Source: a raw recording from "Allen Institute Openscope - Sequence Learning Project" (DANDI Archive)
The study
Head-fixed mice on a running wheel passively watch three 2 s natural movie clips (A, B, C) while two-photon microscopy images four visual cortical areas at two depths each. Random-order sessions come before and after training on the fixed order A-B-C. It asks whether cortical neurons come to predict a learned sequence, and whether this is common to several areas.

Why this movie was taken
One recording of many, not chosen for what it shows. It is a random-order session with three earlier training sessions on record, 38 min in. Awake male mouse 683238, 108 days old, Cux2-CreERT2;Camk2a-tTA;Ai93(TITL-GCaMP6f); lateromedial visual cortex (LM), 271 µm deep. GCaMP6f in upper-layer excitatory neurons brightens when a cell fires. Left: fluorescence. Right: same field as dF/F against each pixel's median in this clip, 0 to +49%; flickering speckle is noise. 142 frames, about 0.42 s apart (4 raw frames averaged), 0 to 59.32 s; 1.18 µm pixels. Onsets (s): A 8.8, 16.8, 26.8, 44.8, 50.8, 54.8, 58.8; B 0.8, 2.8, 4.8, 6.8, 22.8, 30.8, 38.8, 48.8; C 12.8, 14.8, 18.8, 40.8, 46.8, 56.8; grey otherwise. Wheel speed 0 throughout. Motion-corrected, cropped, smoothed; the picture may be rotated or mirrored.

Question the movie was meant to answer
Which cells, if any, change brightness, when, and does this relate to the clip or grey screen shown?

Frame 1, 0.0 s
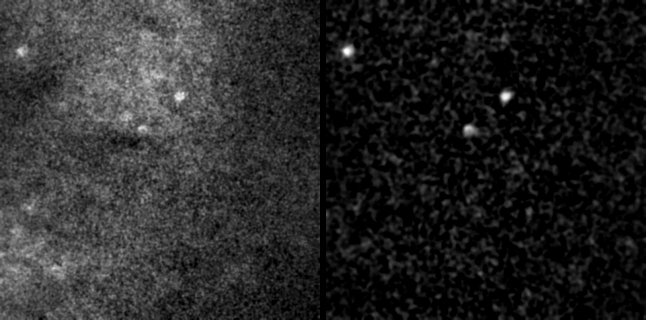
Excitatory neurons of upper-layer LM, a higher visual area, are filmed here in an awake, stationary mouse. They receive input from V1, other cortical areas and thalamus, and combine it with local recurrent excitation and with inhibition from interneurons that are unlabelled here. When a cell fires, calcium enters through voltage-gated channels and binds GCaMP6f. The sensor brightens within tens to hundreds of milliseconds and fades over several hundred more, so each flash reports recent spiking, most reliably bursts. The diffuse glow around the cell bodies is probably labelled dendrites and axons plus out-of-focus cells, and the dark gaps are probably vessels. The experiment asks whether clips A, B and C recruit particular cells, and whether training on A-B-C left any trace of prediction now that order is random.

At this moment the population is mostly quiet, but three scattered, compact sources, probably somata, stand well above their own medians, so they have probably just fired. The rest of the field shows only speckle, which fits the sparse firing known in layer 2/3. The listed screen is grey, with B due at 0.8 s, so this activity could be spontaneous. A response to something shown before the recording window is also possible, and one frame cannot separate the two.

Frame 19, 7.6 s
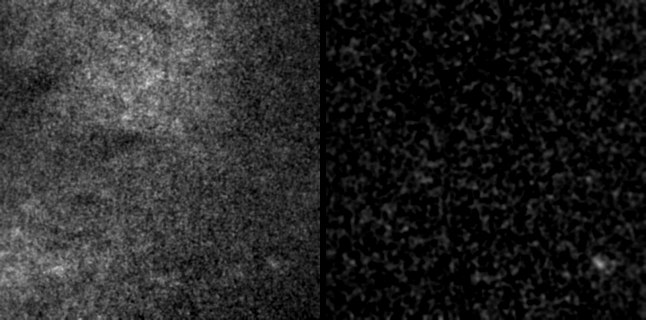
Clip B now plays four times back to back, and LM answers with a few cells firing in turn, not with a population-wide surge. Two of the three cells active at 0.0 s have faded strongly by 1.3 s, as GCaMP6f should when spiking stops and calcium is cleared. The third dips at 0.8 s, climbs again to 2.1 s and returns more weakly at 4.2 and 6.3 s. It therefore fires separate bursts, roughly 1 to 1.5 s into each of the first three Bs, but none in the fourth. A close neighbour is active alongside it, peaks at 5.9 s and is also quiet by 7.6 s.

Elsewhere, a different cell lights up in the sample straddling the third onset, peaks at 5.0 s and is nearly dark by 6.3 s. Another cell is weakly active at 7.6 s, within the fourth B.

No cell has answered every B. The repeating cell is a candidate for B drive, but it was already active on grey, so ongoing activity remains plausible. The diffuse signal does follow the clip: in each B it rises after about 0.5 s and then falls by about 4–6% within one sample, 1.6–1.9 s after onset. Dendrites and axons carrying B's input could do this; stray screen light is the alternative.

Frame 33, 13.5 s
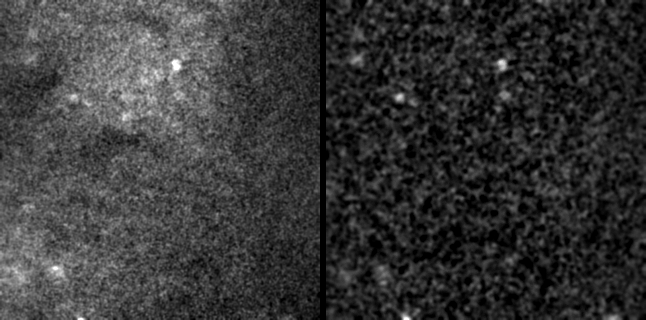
LM moves from sparse, scattered firing to a more synchronous response 0.7 s after C begins. The cell active at 7.6 s is fading at 8.4 s, while B is still on. A then draws little until late in the clip, when one neuron brightens strongly at 10.1–10.5 s and two others weakly; one of the weak ones is the cell that flashed in the third B. At 10.9 s, just after A ends, three further cells flash and mostly fade by 11.4 s, which could reflect late-A spiking or a response to the clip ending.

At 13.5 s several neurons are bright together, some strongly, including at least two that showed no clear signal at 12.6 s. That timing fits visual drive from C. Not all of it need be evoked: one cell beside a newly bright neuron was active through the grey, and another was faintly up at 12.6 s, around onset.

The diffuse signal also rises across the field, to its highest level so far. It rose in each B too, so clip content probably sets it, either through shared activity in dendrites and axons or through stray screen light; the tissue stays in register. One C presentation cannot separate clip selectivity from a response to grey ending, or show prediction.

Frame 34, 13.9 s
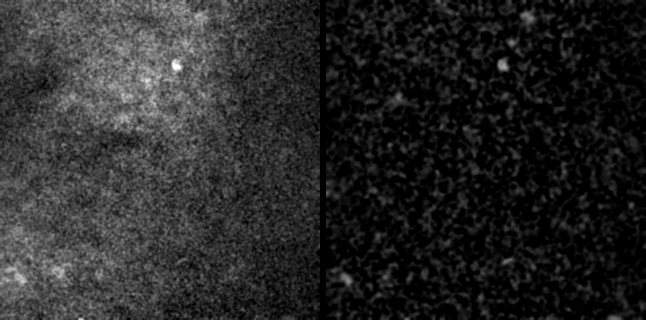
The synchronous response to C breaks up within about 0.4 s, although the clip runs until 14.8 s. Most neurons bright at 13.5 s are now faint or lost in the noise, fast enough for GCaMP6f to be releasing calcium after a brief burst. One strongly active neuron stays bright, only slightly dimmer, so it probably kept firing. Its weaker neighbour has gone quiet.

Meanwhile another neuron, barely evident at 13.5 s, becomes moderately active, and a second brightens from a faint signal. Activity is therefore partly passing to other cells, which could reflect changing movie content, though spontaneous firing remains possible. Local inhibition or adaptation may help cut the first response short; neither is visible here.

The diffuse signal falls across the field in the same step, 1.1 s into C. It fell just as abruptly late in each of the four Bs, so a clip-timed drop in dendritic and axonal activity, or in screen light reaching the detector, is likelier than movement. The resting structures keep their positions and pattern through the drop, though a very small depth shift cannot be excluded.

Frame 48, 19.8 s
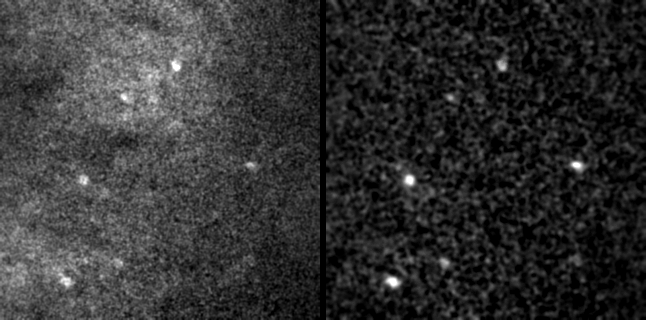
LM goes quiet, then fires again as a group within 1 s of the third C. By 14.7 s, still in the first C, the neuron that outlasted the others has also faded. The second C recruits almost no cell bodies, yet the diffuse signal rises and then falls at 16.0 s, 1.2 s in, much as in the first C. Input may have reached the neurites without driving these somata, perhaps through adaptation; stray screen light would also produce the diffuse change.

A strong flash at 16.8 s had begun weakly at 16.4 s, so it probably reflects spiking late in C. In A, the cell that was weakly active 1.3 s into the first A fires again at 17.7–18.1 s, 0.9–1.3 s after onset, a first hint of a repeatable A response.

At 18.9 s a neuron flashes strongly. Each sample pools about 0.4 s, so this could be fast drive from C or late-A spiking. At 19.4 s, 0.6 s into C, the neuron that stayed bright at 13.9 s is active again, at a similar point in the clip, making it a candidate C-driven cell. At 19.8 s three other neurons are strongly active, while the 18.9 s cell fades and a cell weakly active since A persists. The diffuse glow rises again, as in both earlier Cs.

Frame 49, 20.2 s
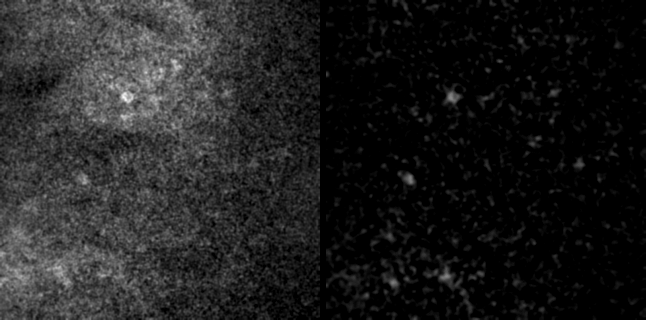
The group response to C collapses within 0.4 s, with the clip still on until 20.8 s. The three strongly active neurons dim together, one to a moderate level and two to fainter traces, and the neuron shared with the first C falls by more than half. GCaMP6f fades this way when brief bursts end.

One neuron brightens against the trend. It is the cell that flashed at 18.9 s and was only weakly raised at 19.8 s, so it has probably begun a second burst. It shows a ring, as expected when the sensor fills cytoplasm around a GCaMP-poor nucleus. The ring was already present at 18.9 s, so it gives no sign that the focal plane has moved.

The diffuse signal from dendrites, axons and out-of-focus cells drops across the field in the same step, 1.4 s into this C. Comparable drops came 1.1 and 1.2 s into the two earlier Cs and late in the Bs, while the tissue stays in register. This points to something timed by the clip: the end of shared neurite activity, or a change in screen light. Local inhibition could help end the response but is not visible here.

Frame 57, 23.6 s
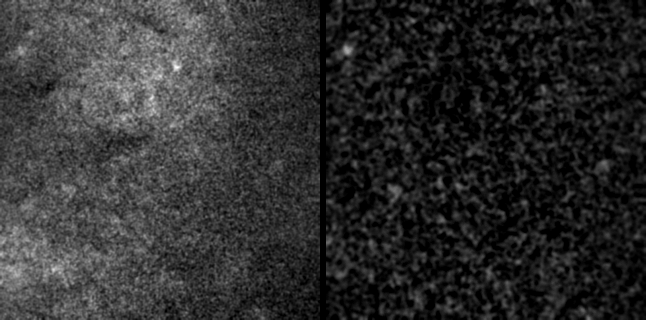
LM closes the third C with one neuron, then restarts on grey before B appears. The ringed neuron brightens further at 20.6 s, just before C ends, while the population dims, so it has probably fired again. It is dark by 21.5 s, 0.7 s into grey, consistent with firing stopping and calcium being cleared.

On grey, the neuron shared by the first and third Cs starts to rise by 21.5 s and by 22.7 s is at least as bright as it was in C. It therefore does not need C in order to fire, which weakens it as a C-driven cell. A few weaker sources join it around 22.3 s.

A different neuron is bright in the 22.7 s sample, which straddles B's onset, and at 23.1 s, then is nearly gone at 23.6 s. It probably fired a brief burst that may have begun on grey, so drive from B is doubtful. By 23.6 s the cell that fired in the first three Bs is active again, 0.8 s into this one. The diffuse signal rises as well, as it did in each earlier B.

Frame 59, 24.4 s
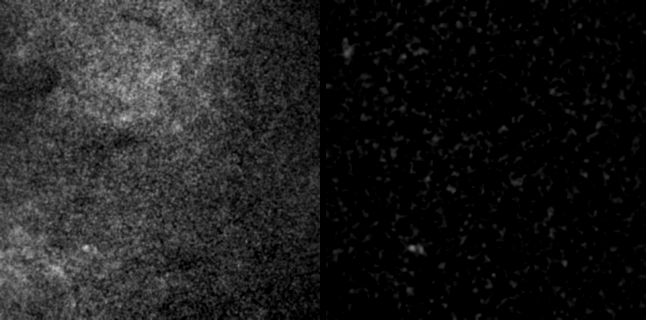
LM continues through B with single cells, while the diffuse signal falls 1.6 s into the clip, as it did 1.6–1.9 s into all four earlier Bs. The cell active at 23.6 s brightens slightly at 24.0 s and is weaker by 24.4 s. It is the one that fired early in the movie, and it has now been active roughly 1 to 1.5 s into four of five Bs. That makes it the best candidate for a B response, although it also fired on grey at 0.0 s. A weaker cell across the field is up at 23.6 and 24.0 s and is lost by 24.4 s.

The neuron that climbed on grey fades over several samples, from its peak at 22.7 s to near its quiet level at 24.4 s, as expected when firing stops and calcium clears. Its decline began well before the diffuse drop and the tissue stays in register, so loss of focus is not needed to explain it. A clip-timed fall in neurite activity, or in stray screen light, explains the diffuse drop better than movement does.

Against this darker field a small paired source brightens, probably a neuron newly firing.

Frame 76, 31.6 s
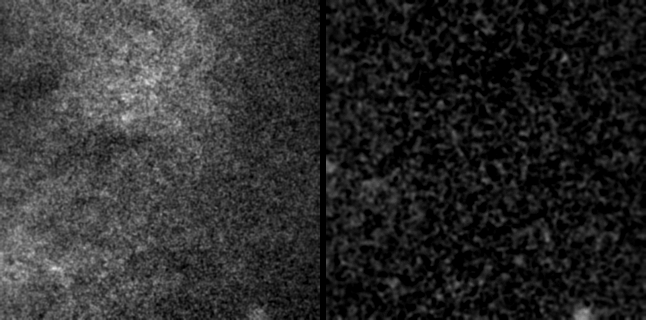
LM falls quiet on grey, then fires in A with a small group that includes a cell seen in A before. The paired source has faded by 25.7 s, and a cell lit at 26.5 s and weaker at 26.9 s began too early to be answering A. At 27.3 s, 0.5 s into A, one neuron flashes strongly, and at 27.8 s others are active with it. Among them is the cell that fired in both earlier As, again about 1 s after onset. It has now done so in all three, so it is the strongest candidate yet for a clip-driven response, although it also fired once in B and the rest of the group varies.

The neuron that climbed on grey at 22.7 s is active through most of A, peaks at 28.2–29.0 s and fires again on grey at 30.3–30.7 s, so it does not respect clip boundaries. The neuron that showed a ring in C flashes at 29.0 s, just after A ends, which could be late-clip spiking or a response to offset.

A neuron at the field's edge glows at 30.3 s, on grey, and still at 31.6 s, so B did not start its activity; it probably fired repeatedly. The diffuse rise during B has no compact new source and matches every earlier B.

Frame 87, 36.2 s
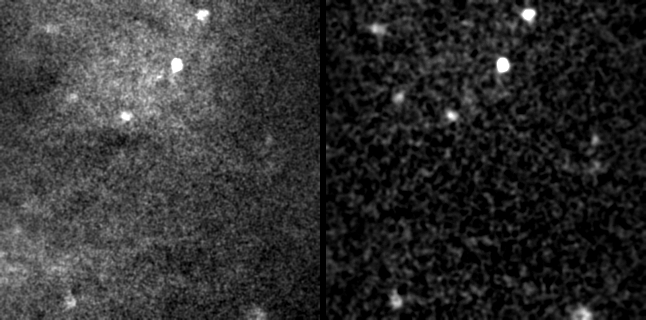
LM's largest recent burst of activity develops on grey, so internal drive can recruit a group of these neurons without a clip. B draws almost nothing at 32.4 s, late in its run. At 33.2 s, 0.4 s after it ends, one neuron flashes strongly; it is the one that has already fired in C, in A and on grey. It dips by about 40% at 33.7–34.1 s, is strong at 34.5 s, slightly weaker at 35.3 s and strong again at 36.2 s. It never returns to its quiet level, so it probably fires separate bursts with calcium only partly cleared between them.

Others join: one cell appears by 34.1–34.5 s and then weakens, while another climbs from weak to very strong by 34.9 s. The neuron at the field's edge, weaker around 34 s, brightens again. At 36.2 s, 3.4 s into grey, at least three more cells light up. Recurrent excitation or an arousal change could drive this. The diffuse signal rises gradually too while the screen is unchanging, so screen light cannot be the cause; active dendrites, axons and out-of-focus cells are the simplest explanation. Such grey activity weakens the case that the earlier group responses to C were clip-driven.

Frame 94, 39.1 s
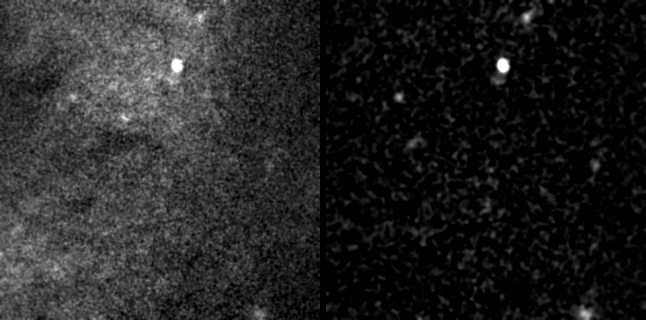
LM sustains its grey-period activity for nearly three more seconds, but with changing members. Two neurons active at 36.2 s are lost within about 0.4 to 1.7 s. Another peaks at 36.6 s and drops sharply by 37.0 s, as expected when a brief burst ends and calcium is cleared. A fourth nearly fades, then brightens again by 37.9 s, probably firing a second time, as a weaker cell near it joins.

The brightest neuron stays strong throughout, too long for one burst, so it probably keeps firing; the display's ceiling may hide individual bursts. A source beside it climbs from about 37 s, peaks at 38.3–38.7 s and shows a thin process, so it is more likely a neighbouring neuron with a calcium-filled dendrite than part of the brightest cell. The neuron at the field's edge also persists.

At 39.1 s, 0.3 s into B, no new cell responds and several active ones weaken. B could have engaged local inhibition, but some decline had begun before onset. The diffuse signal dims in the same step, which fits the weaker activity.

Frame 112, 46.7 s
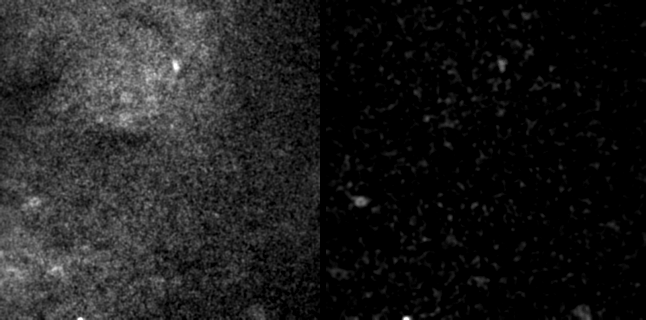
LM's grey-period activity winds down through B and C, then partly restarts on the next grey, so the same cells again fire without a clip. By 40.4 s, late in B, most companions of the brightest neuron are gone and the cell at the field's edge is weaker. That neuron dims by 41.7 s and is near its quiet level by 43.3 s, so its firing has probably stopped, with calcium cleared.

No strong new cell appears at 41.7 s, 0.9 s into C, close to when the earlier group responses occurred. The diffuse signal still rises and then falls 1.3 s in, as in all three earlier Cs. So the clip's timing shows in the diffuse signal while recruitment of somata varies, perhaps with brain state. Two neighbours flash at 42.9 s, just after C; one also flashed as the second C ended, so it may respond late in this clip.

At 44.2 s, on grey, the brightest neuron, a former companion and the edge cell are active again, suggesting shared internal drive. At 45.9 s, 1.1 s into A, the cell that fired in the three earlier As fires again. By 46.7 s the brightest neuron is weaker but not yet quiet, another neuron is moderately active, and one at the border, already active on grey, is strong. C has not yet begun.

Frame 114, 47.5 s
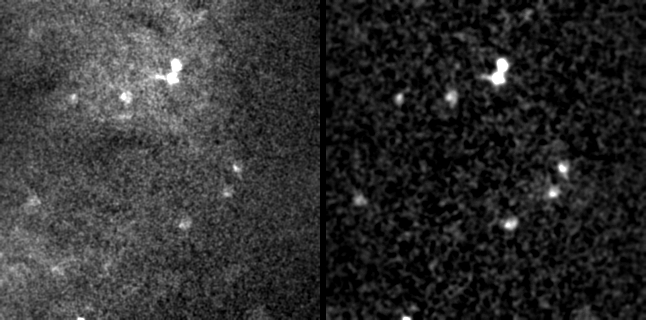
LM fires as a group within 0.7 s of C's onset, strengthening the case that this clip can drive the population. Just before, only a cell at one side, the border cell and the long-active brightest neuron, still part-way through fading, were above their quiet levels. At 47.1 s, 0.3 s into C, one neuron flashes strongly while several others begin to rise; by 47.5 s it has dropped, as after a brief burst. It is the cell that flashed at 18.9 s, early in the third C, though it also fired just after an A.

Meanwhile the brightest neuron and the neighbour beside it climb to the display's ceiling, and the neighbour's thin process lights up again, probably a dendrite filling with calcium during strong firing. Three others, spread across the field, also brighten, and a former companion from the grey bout newly appears.

The diffuse signal rises as in every earlier C, but one cell falling while others climb shows that the somata are not simply following it. The latency matches the first and third Cs. The near-silence of somata in the second and fourth implies an unreliable, perhaps state-dependent response, and prediction remains untested.

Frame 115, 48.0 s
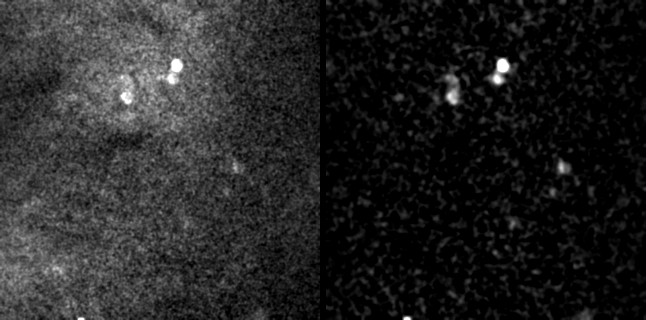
The group response to C shrinks to a few neurons within 0.4 s, 1.2 s into the clip. In the adjoining pair, one neuron stays at the display's ceiling and probably keeps firing. Its partner dims and its thin process fades, as expected if its burst has ended and calcium is clearing, fastest in the thin dendrite. Four other neurons weaken at different rates: one stays moderate, two become faint and one is lost. Another holds steady as a dimmer source appears beside it, probably a neighbour starting to fire, and the border cell persists.

The diffuse signal falls too, as it has 1.1–1.4 s into all four earlier Cs, including the two that recruited hardly any somata. The fall therefore does not depend on this group of cells going quiet. Shared drive to dendrites and axons that ends at a fixed point in the clip would explain it, as would a change in stray screen light. The tissue stays in register, so movement is unlikely. The somata fade at different rates, which a common change in background cannot produce, so their bursts probably ended separately.

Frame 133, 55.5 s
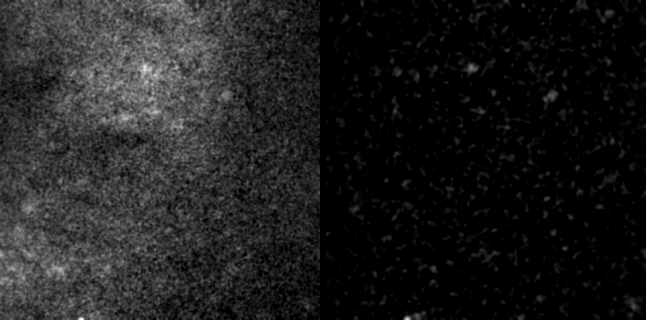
LM recruits its largest A group of the movie, then a much smaller one when A returns, so the population response to this clip is unreliable. The brightest neuron from C dims through 49.6–50.1 s, then is strong again at 50.5 s, late in B, and at 51.7 s in A, so it probably fired again. Its earlier companion stays active into B but is dark by 50.5 s, when another neuron has come on. One further neuron flashes at 49.6–50.1 s, 0.8–1.3 s into B.

At 50.9 s, in the first moments of A, two cells that were active in C reappear. At 51.3 s, 0.5 s in, several new neurons flash together across the field; most are weaker by 51.7 s, while one is still brightening. The cell that fired in the four earlier As is silent. By 53.0 s, just into grey, most have faded and a different neuron is lit. It lingers at 54.3 s, as the border cell, silent since B, fires again.

In the next A, one neuron is bright from 54.7 s, around onset, and another flashes at 55.1 s. By 55.5 s only faint sources and the border cell remain. Adaptation, brain state or the preceding stimulus (B before, grey now) could explain the difference; one pair cannot show prediction.

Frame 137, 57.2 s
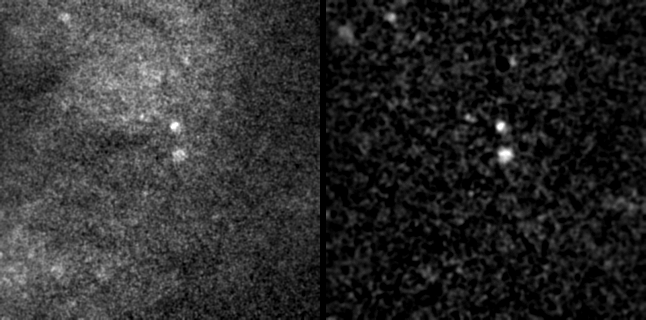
LM fires through the rest of A with a few neurons taking turns, and C arrives while some are already active. At 56.0 s, 1.2 s into A, one neuron flashes strongly, and the cell that was bright at A's onset is weakly up. The weaker cell is nearly lost by 56.4 s and the border cell has gone dark, but the strong one stays bright to 57.2 s, too long for one short burst, so it probably keeps firing.

At 56.8 s a close neighbour and a distant cell light up. That sample begins at about C's onset and pools some 0.4 s, so their spiking could be a fast response to C, late-A firing or spontaneous; anticipation cannot be tested here.

By 57.2 s, 0.4 s into C, the neighbour is brighter and another cell newly appears, which C could drive. The diffuse signal also rises everywhere, as it has in each earlier C.

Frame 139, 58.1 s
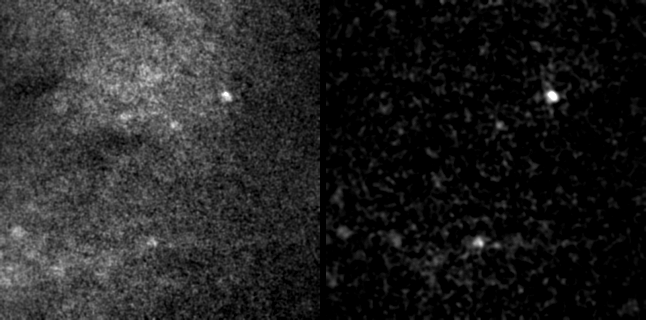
LM hands its activity from cells already firing when C began to neurons that switch on during the clip, so C is a plausible driver of the newcomers. In the neighbouring pair, one cell falls from strong to faint by 57.6 s and is then lost. Its partner fades mainly in the next step, so their bursts probably ended separately. The distant cells active at 57.2 s also disappear.

A neuron that was quiet as C began is moderately active at 57.6 s, 0.8 s into C, and at the display's ceiling by 58.1 s. It had also fired at the start of the preceding A, so it is not specific to C. It began rising before the diffuse signal dropped, which favours continued spiking. Another cell appears at 58.1 s and is probably newly firing.

All six Cs now show a diffuse rise followed by a drop 1.1–1.4 s in, whether or not many somata fired. Such timing rules out random movement as the main cause and leaves clip-locked neurite activity or stray screen light. Which cells join still varies.

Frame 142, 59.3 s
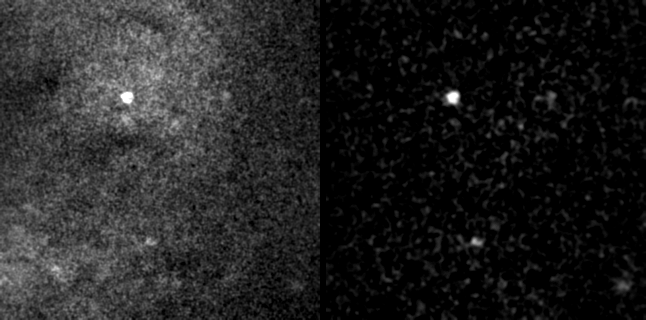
LM passes from the end of C into A by letting its C-period firing run down and then switching on one different neuron. The brightest cell from C dims by 58.5 s, with C still on, and is weak by 59.3 s. Its spiking probably stopped before A began at 58.8 s, leaving calcium to clear. The cell that appeared with the diffuse drop stays moderately bright through 58.9 s, so it probably kept firing, before weakening.

At 59.3 s, 0.5 s into A, a neuron with no clear signal at 58.9 s reaches the display's ceiling. So abrupt and compact a rise, without a matching field-wide change, is best read as a burst. Its latency fits visual drive, but it is the neuron that flashed early in the third and fifth Cs, so it is not selective for A and may fire after several kinds of onset or spontaneously.

Overall, sparse, shifting groups fire during clips and grey. C gives the most recurrent group response, but not every time. One cell fired about 1 s into four of six As, the most repeatable single-cell timing here. This minute cannot show learned prediction.

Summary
Upper-layer excitatory neurons in LM combine visual input with recurrent excitation and inhibition. GCaMP6f reports their recent spiking as somatic flashes that fade over hundreds of milliseconds; in population imaging of such mice, isolated single spikes are mostly missed (PMC8060029). Over this minute firing stayed sparse: small groups, with changing members, mostly lit up for one or a few samples.

Three cells were active on grey at 0.0 s. Repeated B (0.8–8.8 s) drew cells one after another. C was followed by group activity at 13.5, 19.4–19.8 and 47.1–47.5 s and by a smaller set at 57.2–58.1 s, but by almost none in the Cs starting at 14.8 and 40.8 s. A recruited groups at 27.3–27.8 and 51.3 s, one or two cells at 54.7–55.1 s, and one strong cell at 59.3 s. A large bout also developed on grey from 33 s and lasted into B at 39 s.

LM therefore seems to mix visual drive with ongoing internal activity. Brain state and adaptation may explain the variability; neither was measured. The diffuse signal followed the clips far more regularly than the somata did, and the tissue stayed in register, so movement explains little.

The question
The movie answers this partly. Individual neurons clearly change brightness, and when they do so is visible, but most are only weakly linked to the stimulus. C has the most recurrent group association: about five cells switch on in its first 1.2 s, against 3.7 for A, 2.9 for grey and 1.5 for B, a difference that could just arise by chance (shuffle p about 0.03).

Two single cells repeat. One fired 0.9–1.3 s into four of six As (10.1, 17.7–18.1, 27.8 and 45.9 s) and otherwise clearly only once, in B. Another fired roughly 1 to 1.5 s into four of the first five Bs, but not in the last three, and also on grey. Both were picked from many cells, so they are candidates, not proof.

Grey is not a quiet baseline. The brightest neuron fired in C, A, B and grey, and was raised in about half of all samples, so change measured against its own median understates it. The cell bright in A at 59.3 s also fired in C at 18.9 and 47.1 s. Neither looks clip-selective. Learned prediction cannot be tested here: order is random, presentations are few, and there is no pre-training comparison.

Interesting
1. One neuron stayed well above its quiet level for about ten seconds (32–43 s) across grey, B and into C while its companions came and went, and it fired strongly again in C. It could belong to a recurrently connected group engaged by both internal drive and vision. The shared activity is fairly certain, the connectivity a guess. Correlations over the full session, then holographic stimulation of that cell, would test it.

2. The diffuse signal rose and then fell in all six Cs, dropping 4–6.5% within one sample 1.1–1.4 s after onset, and fell 1.6–1.9 s into all eight Bs; no grey period had a drop above 1.4%. The timing is therefore clip-locked with high confidence. In V1, neuropil does respond to visual stimuli more reliably than somata (PMC5519560), so clip-driven dendrites and axons are a good explanation. Stray screen light is not excluded, because the change is nearly uniform across bright and dim tissue. However, the diffuse signal also rose on unchanging grey at 35–36 s, and in a V1 recording from another mouse C's diffuse profile peaked later. A screen-light control, with the laser shuttered while the clips play, would separate them.

3. C drew almost no somata at 16.0 s, immediately after another C, suggesting repetition suppression. However, C also drew little at 41.7 s without an immediate repeat, and the diffuse signal rose and fell both times, so any loss would lie in recruiting these cell bodies. Confidence is low. Comparing repeated and non-repeated clips across the session, with pupil size as an arousal measure, would test it.

